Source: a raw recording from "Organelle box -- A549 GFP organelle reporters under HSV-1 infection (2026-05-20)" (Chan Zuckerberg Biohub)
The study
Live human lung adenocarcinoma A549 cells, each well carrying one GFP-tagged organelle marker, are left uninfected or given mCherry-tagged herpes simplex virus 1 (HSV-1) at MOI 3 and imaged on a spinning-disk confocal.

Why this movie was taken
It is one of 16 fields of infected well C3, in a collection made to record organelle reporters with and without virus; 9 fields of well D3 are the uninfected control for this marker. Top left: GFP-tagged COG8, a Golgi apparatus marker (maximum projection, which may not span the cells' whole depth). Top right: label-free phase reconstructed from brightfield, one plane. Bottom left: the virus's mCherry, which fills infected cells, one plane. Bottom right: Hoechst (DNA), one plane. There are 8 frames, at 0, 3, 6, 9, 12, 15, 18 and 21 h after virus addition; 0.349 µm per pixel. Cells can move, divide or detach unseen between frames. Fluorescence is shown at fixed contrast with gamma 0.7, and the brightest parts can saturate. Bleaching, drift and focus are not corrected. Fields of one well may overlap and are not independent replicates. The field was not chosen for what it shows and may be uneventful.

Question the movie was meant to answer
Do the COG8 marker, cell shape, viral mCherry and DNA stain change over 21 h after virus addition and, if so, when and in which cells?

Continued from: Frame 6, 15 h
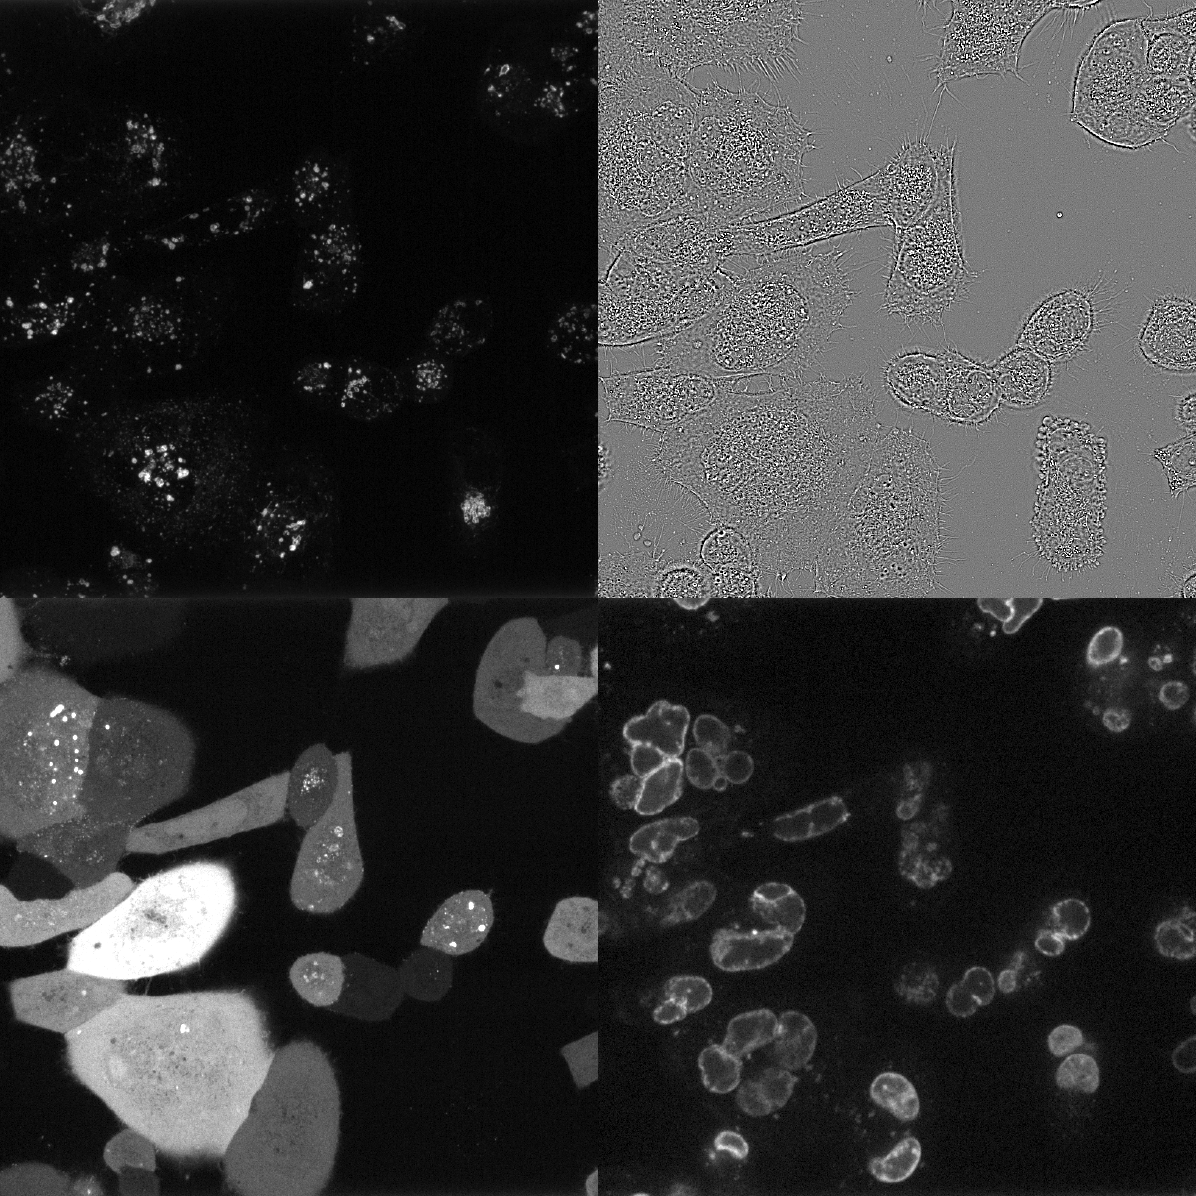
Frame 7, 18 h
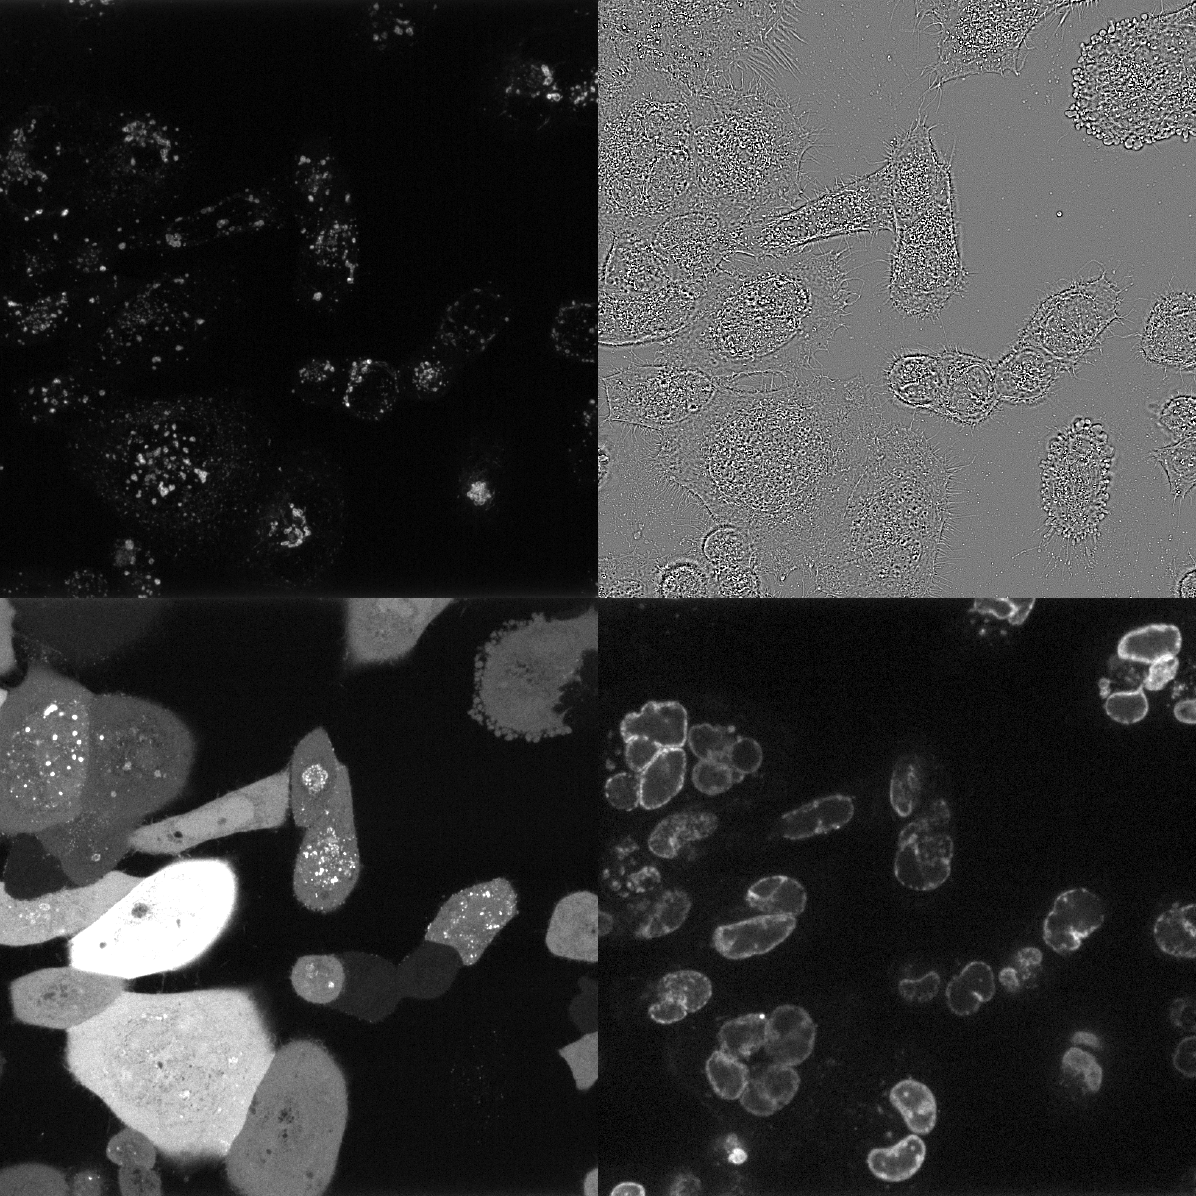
Viral expression keeps rising in the late starters but is slowing in the early moderate cells, and cells remain separate outside the large lower-left one. In the gap-edge pair, the upper cell has brightened until it nearly matches the lower one. The lower cell has not dimmed as mixed cytoplasm would require, so the upper cell's own expression explains the match better than fusion. In the upper-right group, the bright neighbour seen at 15 h no longer shows in this plane, blebs have returned to the outer edge, and a sharp step still separates the main cell from a dimmer one. The main cell's mCherry has hardly changed, giving no sign of mixing there. Steps also persist at the process cell and in the small chain.

COG8's coarse bodies in the large cell have separated further, and in the chain's oval cell COG8 lies nearer the periphery while large mCherry puncta give way to many smaller ones. Across the field the puncta do not coincide with COG8 bodies, so they are probably not Golgi fragments.

The lower-left rounded cell's DNA has collapsed into a small, bright clump, raising the case for death, although the cell keeps its mCherry. The lower-right cells contract further with COG8 still compact; mCherry puncta are clearer there but diffuse signal is not, so early or slow infection is as likely as stress.

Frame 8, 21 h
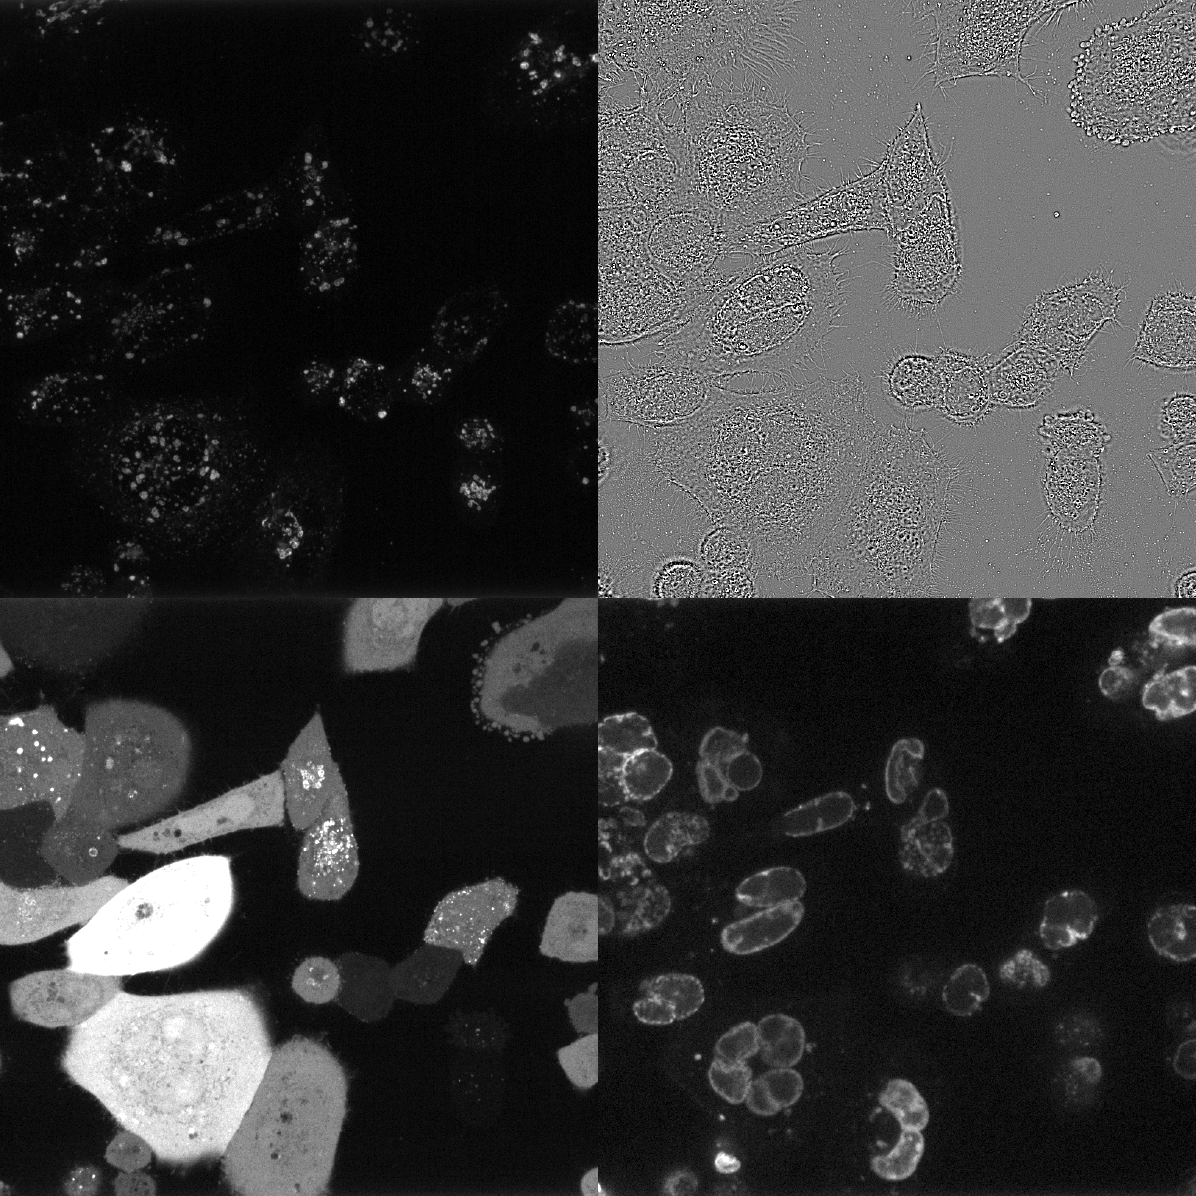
Viral expression is slowing toward a plateau while the Golgi stays fragmented. mCherry is nearly flat in the oval and border cells and still up by a fifth or more in the large cell and its neighbour, a smaller step than before for the late starters. In the large cell, COG8 bodies spread further around the grouped nuclei, and the upper-right group now has coarse, separated bodies, with no sign of a ribbon re-forming.

The former holdout at lower right is changing: its single compact COG8 cluster is now two clusters of small bodies in two adjoining cell bodies, each with faint diffuse mCherry, puncta and dim DNA. Two nuclei were already stacked there, so two overlapping cells probably separated, though division is possible. The faint mCherry favours late infection over stress alone.

A border still runs between the gap-edge cells despite their equal brightness, and in the upper-right group a dimmer cell pushes into the outline of the brighter one with a sharp step between them. Both show that these neighbours kept separate cytoplasms. The lower-left rounded cell's DNA remains a compact bright clump, consistent with dying, but it still holds its mCherry, so its membrane has not obviously ruptured. Most infected cells are still attached.

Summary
HSV-1 uses the host nucleus for transcription and DNA replication, and the secretory pathway for glycoprotein transport and envelopment. At 0–3 h, the A549 cells were spread and motile, with COG8 mostly in compact juxtanuclear Golgi clusters; by 3 h one lower-left cell showed very faint viral mCherry. By 6 h, a lower-left group expressed mCherry and some of its nuclei had Hoechst-poor interiors with DNA at the rim, as expected if replication compartments displaced chromatin. Cells across the field were retracting, including mCherry-dark ones. At 9–12 h, expression rose and reached more cells at staggered times, while COG8 broke into ring-like clumps and then scattered bodies. By 21 h, nearly every cell was positive, at very different levels; expression slowed toward a plateau, many nuclei stayed rim-stained and no Golgi ribbon re-formed. Most cells remained attached. One small rounded cell with collapsed DNA may be dying, though it kept its mCherry. Sharp mCherry borders persisted between most touching cells; the large lower-left cell is the one likely fusion.

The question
Largely answered. All four features change. mCherry is absent at 0 h, just detectable in one cell at 3 h, clear in the lower-left group at 6 h, widespread by 12 h and still rising slowly in some cells at 21 h. Rim-confined DNA begins in some positive cells by 6 h and is common by 12 h. COG8 is mostly compact through 6 h, breaks up at 9 h and is dispersed at 12–21 h. Shape changes by 6 h, but in dark cells too. In two uninfected fields over the same 21 h, COG8 stays in compact clusters, nuclei are not cleared, mCherry never appears and the sheets close their gaps, so these changes go with virus exposure rather than imaging or time in culture; a second infected field repeats them. The lower-right holdout, without diffuse mCherry and with compact COG8 at 15–18 h, then faintly positive with smaller COG8 bodies at 21 h, links Golgi breakdown to infection cell by cell. The mechanism and exact order within a cell are not established: intervals are 3 h, and mCherry probably lags infection. Golgi fragmentation late in HSV-1 infection is known from other work [PMC7948757].

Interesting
First, Golgi breakdown does not scale with mCherry: at 12 h the chain's nearly dark middle cell already has broken COG8. Fragmentation may be triggered early or by a threshold; stress alone is less likely, since uninfected fields keep compact Golgi. Confidence is moderate. Per-cell COG8 and mCherry traces, with a viral DNA polymerase inhibitor to block late expression, would test this.

Second, the large cell is probably a syncytium formed by 6 h. At 3 h faint mCherry stops at the border between two cells; at 6 h the level is even across both within one outline. Their two nuclear pairs then gather, from about 25 µm mean distance from their common centre at 6 h to 16 µm at 9 h and 13 µm at 12 h, around one Golgi field. Confidence is moderate, because equal independent expression or overlap remains possible. Mixing two cytoplasmic dyes, with faster z-stacks and a membrane label, or glycoprotein B-deficient virus, would test it.

Third, bright mCherry puncta appear in infected-well cells, sometimes before diffuse mCherry: two left-hand cells at 9 h and the holdout at 15–18 h had puncta first. They are missing from the two uninfected fields after 0 h, which argues against ordinary autofluorescence, and do not coincide with COG8. They could be lysosomal mCherry, viral aggregates or material taken up from neighbours. Confidence in their nature is low. LAMP1 and viral-antigen staining would separate these.

